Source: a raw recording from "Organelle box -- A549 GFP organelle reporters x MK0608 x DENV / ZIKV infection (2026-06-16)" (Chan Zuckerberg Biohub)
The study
Live A549 human lung adenocarcinoma cells carrying one GFP organelle marker and one mCherry virus reporter per well were filmed with or without dengue or Zika virus, in the antiviral MK-0608 (a chemical inhibitor that blocks viral genome replication) or its solvent DMSO.

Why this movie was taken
It is one of 16 fields of the dengue plus 30 µM MK-0608 arm; other wells are uninfected with DMSO or drug, and dengue-infected with DMSO. Top left: GFP-tagged G3BP1, a stress granule marker. Top right: label-free phase, one plane. Bottom left: mCherry reporter pAL40, a dengue infection sensor; from general knowledge, not the record, such sensors are anchored in the endoplasmic reticulum and move into the nucleus when cut by the viral protease. Bottom right: merge, GFP green, mCherry magenta. Spinning-disk confocal, 0.353 µm per pixel. Only 4 frames, at 0, 6, 12 and 18 h after the first; filming began a few hours after virus was added, dose not given. GFP is a maximum projection that may miss part of the cell depth. Fluorescence is reduced in size, gamma 0.7, and may saturate. Bleaching, drift and focus are uncorrected; cells can move, divide or detach unseen between frames.

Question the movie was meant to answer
In virus-exposed cells given MK-0608, do the distributions of G3BP1 and the sensor change over 18 h, and in which cells?

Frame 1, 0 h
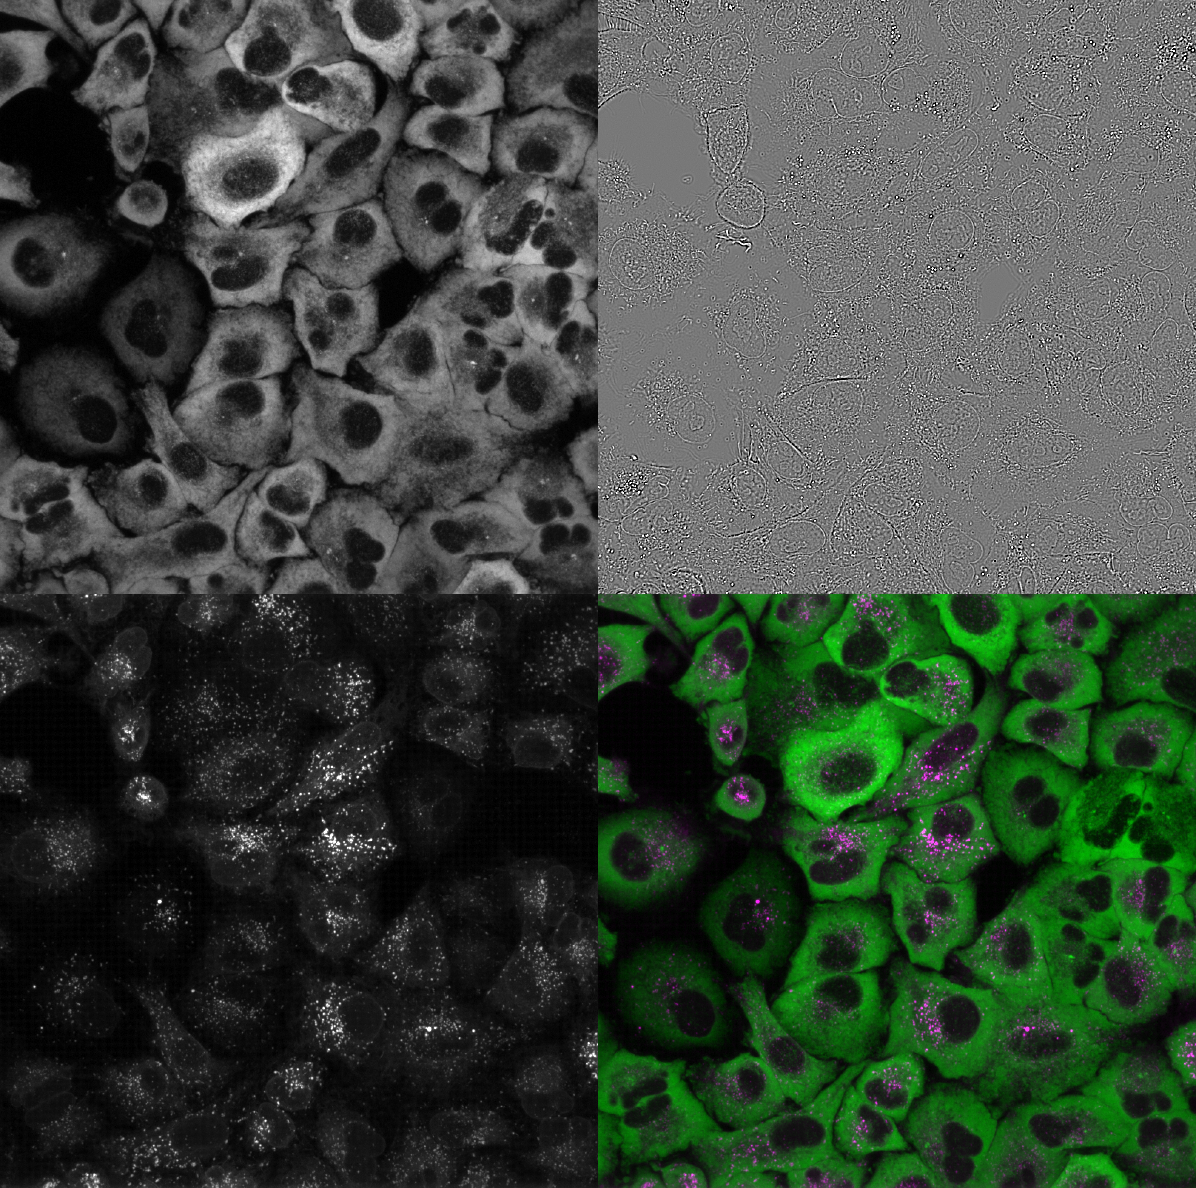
These A549 lung carcinoma cells carry two reporters of dengue infection. G3BP1 is an RNA-binding protein that normally stays dispersed in the cytoplasm; when translation stalls, it condenses with untranslated mRNAs into stress granules, although work elsewhere shows that flaviviruses often suppress this (PMC5225315). The sensor should sit on the ER, where dengue translates its polyprotein, until the viral protease NS2B-3 frees a fragment to enter the nucleus. MK-0608, known as a nucleoside analogue acting on the viral polymerase, should stop genome amplification. Entry and translation of incoming genomes could continue, but probably make too little protease to trip the sensor.

At this point, a few hours after virus addition, no cell shows a clear response. G3BP1 fills the cytoplasm and is largely excluded from nuclei, at levels that vary between cells; the few tiny foci in some cells are too sparse to call a stress granule response, and uninfected wells have them too. The sensor gives a faint cytoplasmic haze, with rims around some nuclei that fit ER and nuclear envelope, plus bright, mostly juxtanuclear puncta, possibly lysosomes holding acid-resistant mCherry. Nuclei hold only a weak haze, about 0.7 of the level in the adjoining cytoplasm, as in uninfected cells, so cleavage is not evident. Many cells have lobed or multiple nuclei, and one beside the gap is rounded, perhaps dividing or detaching. Which cells took up virus cannot be told.

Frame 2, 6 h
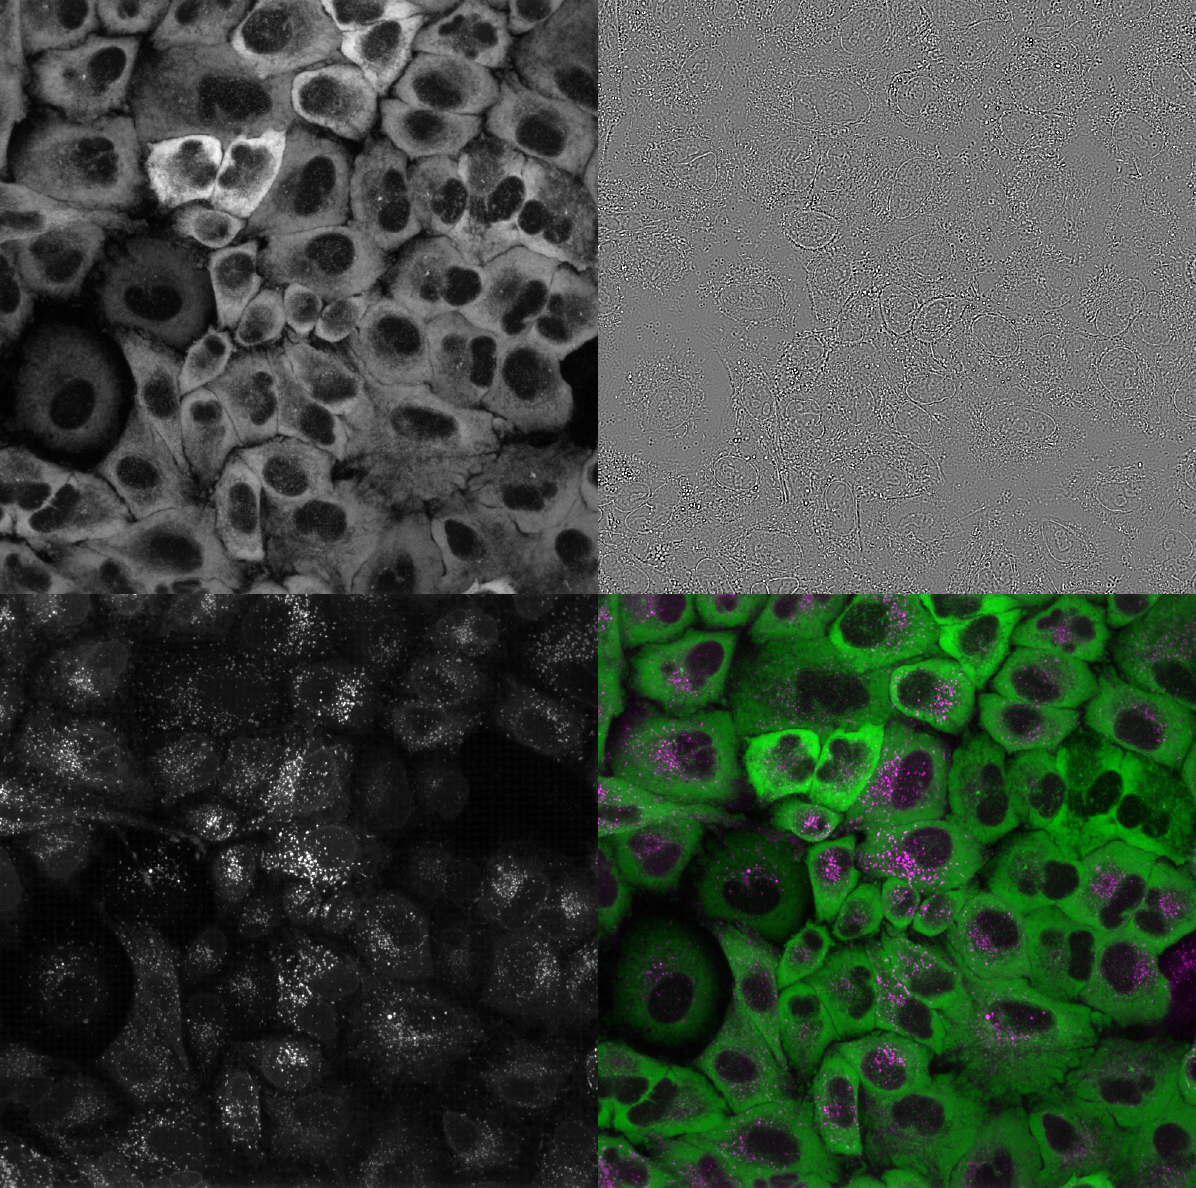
The cells are still growing, with no stress granule response. The cell richest in G3BP1 has been replaced by two adjoining cells of similarly high level, almost certainly its daughters, and small paired cells nearby suggest other recent divisions. Neighbours have spread into much of the upper gap. The rounded cell there may be one of the small, puncta-rich cells now seen nearby, which would argue against death, but six hours is too long to be sure.

G3BP1 remains dispersed in the cytoplasm with only rare foci, so this frame shows no sign of widespread translational arrest. The sensor has not clearly moved either. Its puncta persist around nuclei, and nuclei keep a faint haze at about 0.8 of the level in the adjoining cytoplasm, little changed from 0 h and within the range of uninfected cells. Only 3 of 58 measurable sensor-positive nuclei outshine their cytoplasm, no larger a share than in uninfected wells. A dengue-infected field without drug already has about a quarter of its nuclei filling at this time (11 of 39). Protease, if present here, is therefore still below what the sensor can report, as expected if MK-0608 is holding back genome amplification.

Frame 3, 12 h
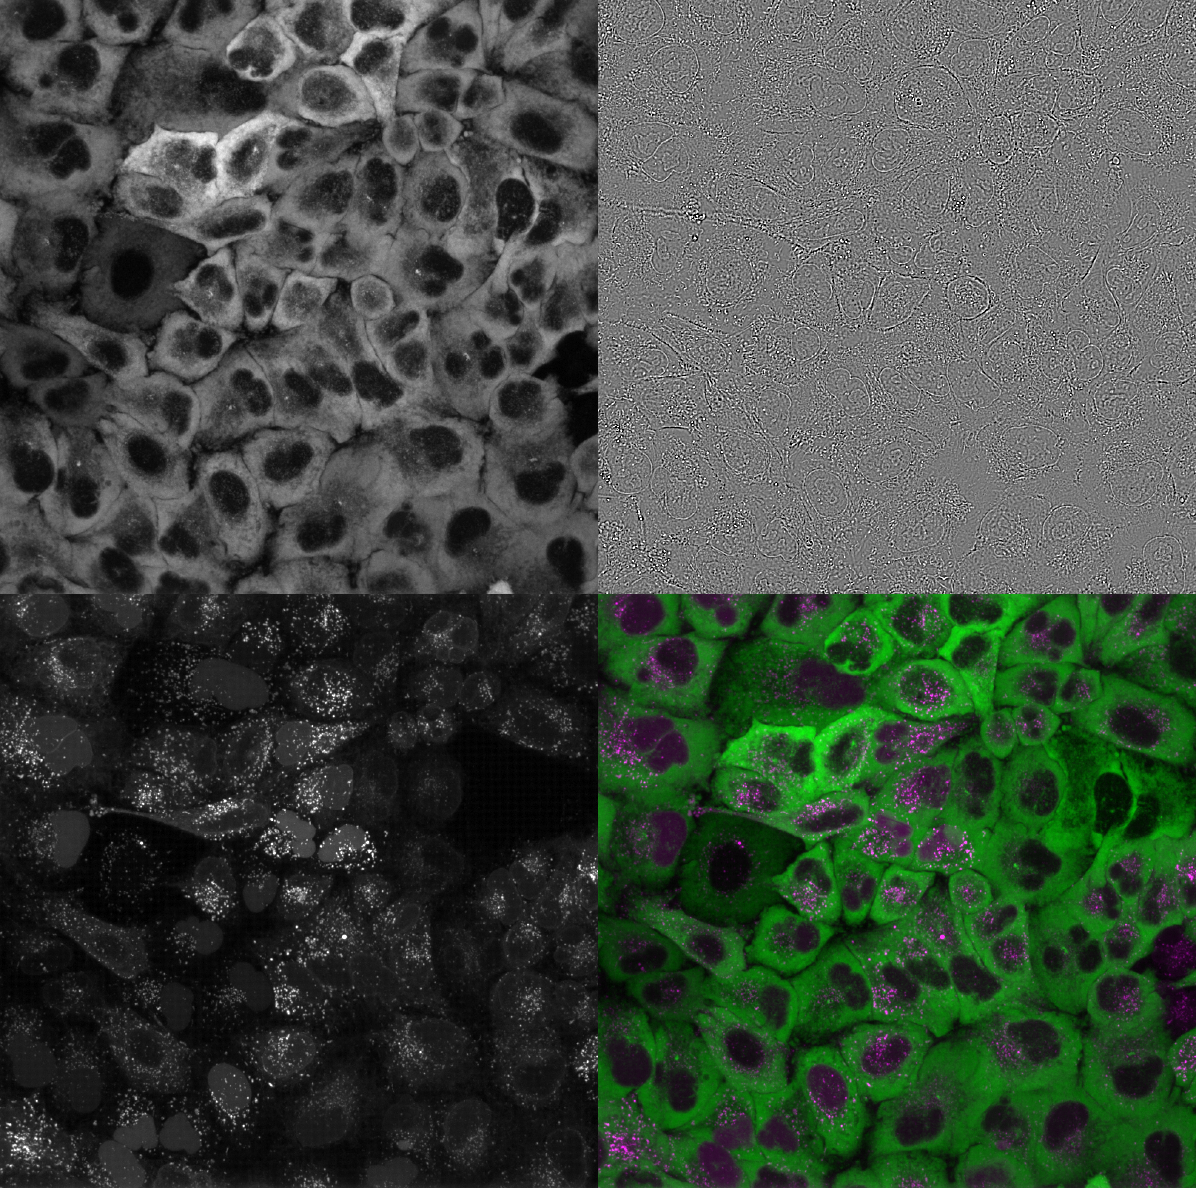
The sensor now accumulates in the nuclei of a subset of cells, as expected if viral protease is cutting it despite MK-0608. The large, dim-G3BP1 cell bordering the G3BP1-rich pair had a dark nucleus at 6 h and a filled one now, about three times brighter, and several cells around the pair have followed. Signal fills whole nuclei, including adjoining lobes, fitting import of a soluble fragment. About 30% of measurable sensor-positive nuclei are filled (20 of 68). Uninfected cells given the same drug show no such filling at this time, so neither the drug nor a focus shift explains it; infection does. In a dengue field without drug almost every reporting nucleus is already filled (39 of 40), so cleavage here appears delayed rather than absent. My expectation that incoming genomes make too little protease now looks doubtful, though incomplete polymerase inhibition could explain this too. Cells with little sensor cannot report either way.

G3BP1 stays dispersed even in cells with filled nuclei. In the undrugged infected field a few cells with filled nuclei have clustered G3BP1 foci by now, so such granules would be visible here if they had formed.

One large, rounded, G3BP1-poor cell has spread against its neighbours. In place of the other lie two adjoining cells that are also low in G3BP1, possibly its daughters.

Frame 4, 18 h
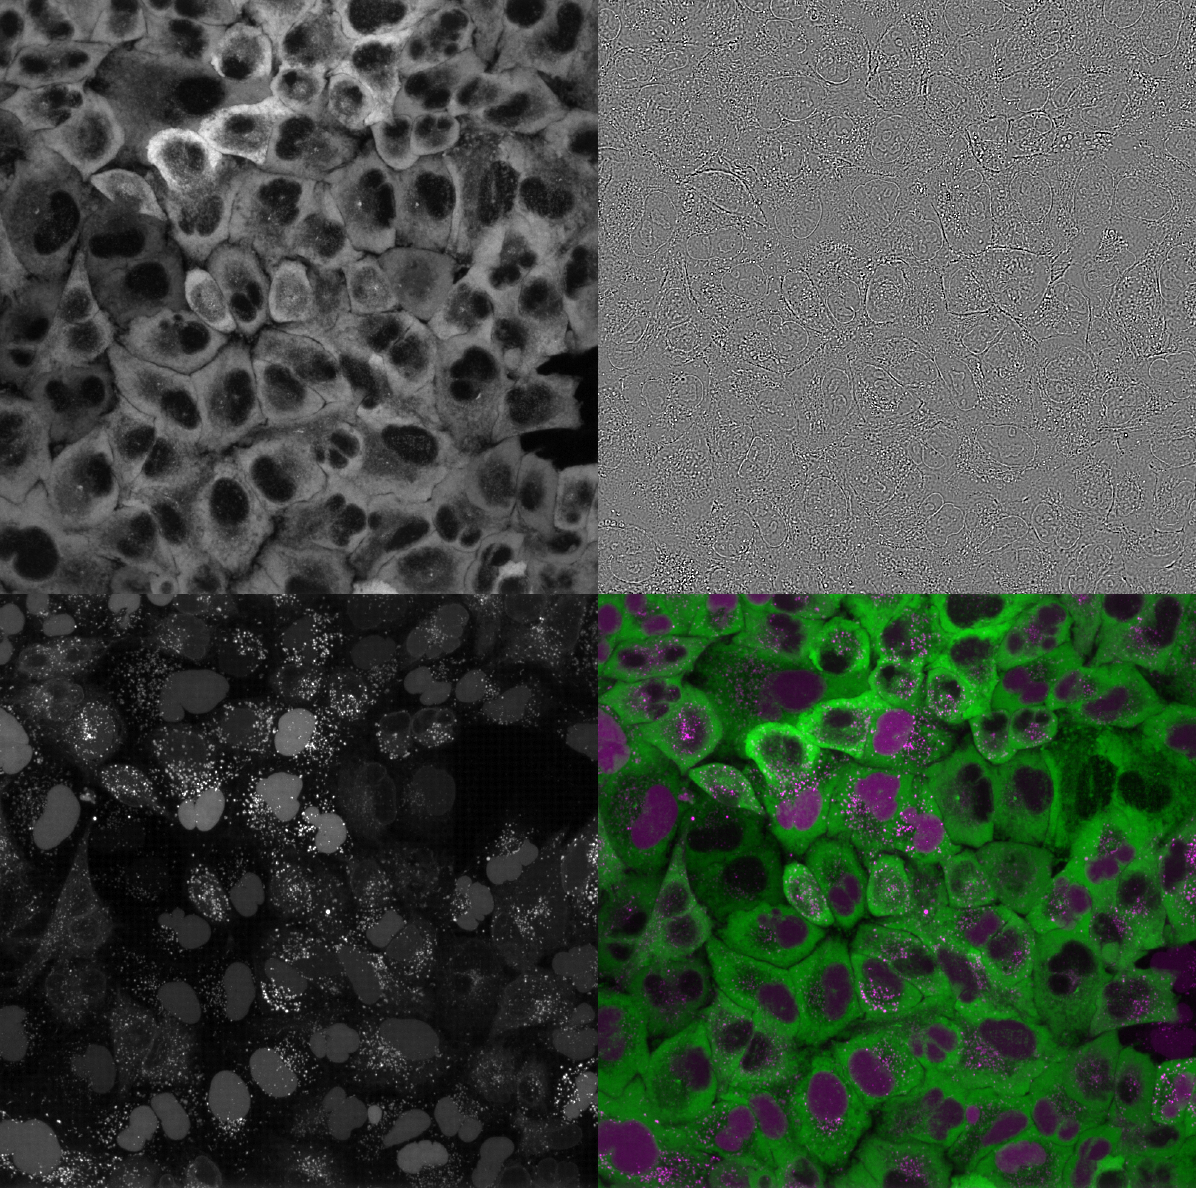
Cleaved sensor is still building up, and the nuclear shift now reaches about half of the measurable sensor-positive nuclei (41 of 76, against 20 of 68 at 12 h). The large, dim-G3BP1 cell's nucleus is about 1.5 times brighter than at 12 h, and many newly filled nuclei lie across the layer. Several sit in cells whose cytoplasm keeps puncta but little haze, as expected if the ER pool is being cut and imported; an elongated pair nearby keeps its haze and dark nuclei. The puncta persist, probably because that material is out of the protease's reach.

Cleavage by viral protease is now the best reading, since uninfected cells, with or without MK-0608, lack bright filled nuclei at 18 h. The undrugged infected field was nearly all filled by 12 h and its nuclei are brighter now, so MK-0608 appears to slow cleavage without preventing it, although each arm is a single well. The steady rise does not prove replication, since a stable fragment would accumulate even from a little protease; slow replication or new infection also remain possible.

G3BP1 stays dispersed, with only isolated foci, in cells with filled and dark nuclei alike. Without drug, a minority of infected cells with filled nuclei carry clustered G3BP1 foci at this time. Cleavage alone therefore does not bring granules; they may need more viral RNA than accumulates under the drug. One G3BP1-rich cell has rounded up, but its nucleus stays dark, and the layer remains largely intact.

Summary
These A549 cells report two steps of dengue infection: viral protease cutting an ER-anchored sensor, and translational arrest gathering G3BP1 into stress granules. MK-0608 should block genome copying, while entry and first-round translation could continue.

At 0 h the sensor formed a cytoplasmic haze and juxtanuclear puncta, nuclei held only a weak haze, and G3BP1 was dispersed. By 6 h the G3BP1-richest cell had apparently divided and neighbours had closed much of the gap, but nuclear sensor was still like that of uninfected cells. By 12 h about 30% of measurable sensor-positive nuclei were filled beside dark neighbours, and by 18 h about 54%, some brighter, often in cells whose cytoplasm kept puncta but little haze. This fits release of a soluble fragment that enters nuclei and builds up, with the puncta probably out of the protease's reach. A related ER-anchored reporter behaves this way in dengue-infected cells, starting about 8 h after infection (PMC9640912). G3BP1 stayed dispersed with rare foci, and the layer grew denser and largely intact.

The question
Largely answered. The sensor's distribution changes: no clear shift by 6 h, a clear one in a subset at 12 h and in about half of reporting nuclei at 18 h. The large, dim-G3BP1 cell bordering the G3BP1-rich pair can be followed from dark at 6 h to filled at 12 h and brighter at 18 h. Other reporting cells keep dark nuclei, and sensor-poor cells cannot be judged. Uninfected cells with or without MK-0608 show no such filling, so the shift depends on virus. A dengue field without drug had begun filling by 6 h and was nearly complete by 12 h (39 of 40), so MK-0608 appears to delay and lessen cleavage, not abolish it; a second field of this well agrees (43% at 12 h, 77% at 18 h). Each arm is one well, so the size of the drug effect is uncertain. G3BP1 shows no widespread condensation at any of the four times, in cells with filled or dark nuclei, though brief granules could be missed. The movie cannot show whether the protease comes from incoming genomes or residual replication, or whether dark cells are uninfected.

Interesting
1. The reporters are expressed as a mosaic. At 6–18 h, sensor-positive cells with almost no G3BP1-GFP occupy the apparent right-edge gap, and by 18 h their nuclei are filled; cells near the upper right have G3BP1 but almost no sensor. Although G3BP1 supports antiviral translation in other dengue work (PMC4081823), G3BP1-GFP level does not predict nuclear filling here at 12 or 18 h, so a few compact, G3BP1-rich cells with dark nuclei are not evidence of protection. I am fairly sure of the mosaic; viral RNA staining and controlled G3BP1 levels would test the rest.

2. A minority of cells in the undrugged dengue field form clustered G3BP1 foci at 12–18 h, in cells with filled nuclei, while neither field seen of this MK-0608 well does. Granules may need viral RNA to reach a level the drug prevents. The difference is clear in the fields seen, but the cause is a guess; replicate wells with double-stranded RNA and eIF2α phosphorylation staining would test it.

3. Both large, G3BP1-poor cells may have divided. Two adjoining low-G3BP1 cells lie in place of one at 12 h; the other had one visible nucleus at 12 h, and two dark nuclei lie in equally dim cytoplasm at its place at 18 h, so it divided or became binucleate, unless a neighbour moved in. Confidence is low to moderate; ten-minute imaging with nuclear and membrane markers would decide.

